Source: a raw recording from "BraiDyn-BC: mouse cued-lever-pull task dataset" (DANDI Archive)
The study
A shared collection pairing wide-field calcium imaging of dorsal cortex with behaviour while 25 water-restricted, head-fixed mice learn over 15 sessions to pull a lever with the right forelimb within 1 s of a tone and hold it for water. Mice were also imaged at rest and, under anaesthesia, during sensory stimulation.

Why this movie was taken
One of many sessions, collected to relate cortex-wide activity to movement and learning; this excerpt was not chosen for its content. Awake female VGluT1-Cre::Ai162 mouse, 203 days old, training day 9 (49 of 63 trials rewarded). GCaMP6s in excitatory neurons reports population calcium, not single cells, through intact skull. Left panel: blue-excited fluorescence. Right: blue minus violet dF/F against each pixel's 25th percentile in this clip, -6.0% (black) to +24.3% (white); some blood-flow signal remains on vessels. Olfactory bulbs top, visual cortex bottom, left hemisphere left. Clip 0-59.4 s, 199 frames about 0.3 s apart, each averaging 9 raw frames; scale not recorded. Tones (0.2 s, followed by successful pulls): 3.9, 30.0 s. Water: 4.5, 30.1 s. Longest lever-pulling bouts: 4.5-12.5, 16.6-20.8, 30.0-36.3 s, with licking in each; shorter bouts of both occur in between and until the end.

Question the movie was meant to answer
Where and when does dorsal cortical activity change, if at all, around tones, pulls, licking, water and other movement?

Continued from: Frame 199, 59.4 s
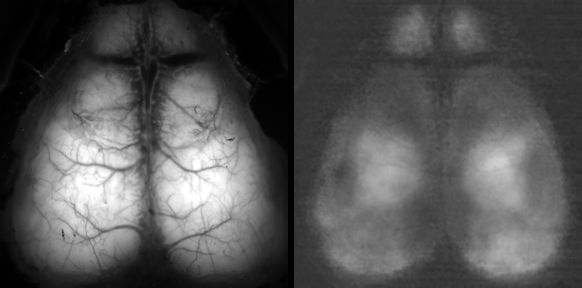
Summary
Excitatory neurons across dorsal cortex switch repeatedly between shared active and quiet states, with GCaMP6s stretching each burst beyond its spikes. Most active states go with recorded pulls and licks. Sensorimotor calcium rises on average 6.5% around the 13 pull-bout onsets, more than after any time shift of the recording, and its 2 s averages follow the load sensor closely (r = 0.87; 0.75 and 0.82 in two other sessions of this mouse). The deepest sensorimotor troughs fall when the body is nearly still (23, 47, 50.7 s).

Before the first tone, activity rose slowly in a still mouse (2.4-3.6 s), then surged and peaked in sensorimotor cortex of both hemispheres around 4.8 s. It faded partly while pulling continued. A left-stronger rise with two peaks (12.9, 14.4 s) began before the long pull ended, during continued licking, and collapsed once licking stopped. An uncued bout engaged the same territories (16.6-20.8 s). The second trial's rise was present by 29.7 s, before its tone, and a second wave came at 33.6-34.5 s. Uncued pulls brought further activations, for example peaking near 25, 45, 49, 52.5, 55 and 59 s. The one clear exception, at 40.2-40.8 s, spared limb areas and had no pull or lick. Delayed blood inflow probably deepens the troughs. Midline vessel flashes mark several onsets; as the brain shifts sideways by less than a tenth of a pixel, displaced blood is likelier than sliding motion.

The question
Largely yes for where, only partly for why. Activity changes around pulls and licking in frontal motor and in lateral and central somatosensory cortex of both hemispheres, with visual cortex joining some bouts and falling in others. It is not even through a long bout (6.6, 32 s). Neither tone nor water is needed (18.0-20.7 s and later pulls). In another mouse's clip, cued and uncued pulls gave similar rises; in a third, missed tones gave no consistent one. Here, though, tone, pull, lick and water come too close together to separate, and activity precedes both tones. Load and lever signals do not show face, whiskers or each limb. Two rewarded trials cannot establish reliable timing, a failed-trial comparison or learning.

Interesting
Frontal motor cortex fades before the central somatosensory foci (24.9-26.7, 55.8-56.4, 58.8-59.4 s). This could be limb feedback outlasting a motor signal. The order is fairly secure, the cause is not. Align many pulls to limb video, and use a faster sensor or electrodes.

Medial frontal or retrosplenial activity around dark limb territories precedes several later bouts by up to about a second (40.2, 48.0, 51.6, 54.6, 57.3 s). Averaged over nine uncued bouts, medial frontal exceeds hindlimb calcium by 4% just before onset, beyond chance, and less strongly in another session of this mouse. It could be preparation, whisking or recovery from a trough. Confidence is moderate: body areas led instead at 37.5 and 44.4 s, and the patches at 27.9-28.5 s faded well before the pull. Add whisker and pupil video, then silence frontal cortex.

The olfactory bulbs follow sensorimotor cortex by about 0.9 s (r = 0.73, against 0.39 without delay), often peaking as a pull ends (26.4, 38.7, 42.6, 46.2, 49.8 s). Two other sessions of this mouse show lags of 0.6-0.9 s. Sniffing is plausible, since in other awake mice sniff timing predicts bulb output [PMC3610170], but slow blood signal could also lag. Record breathing, block the nostrils and compare with a calcium-insensitive fluorophore.

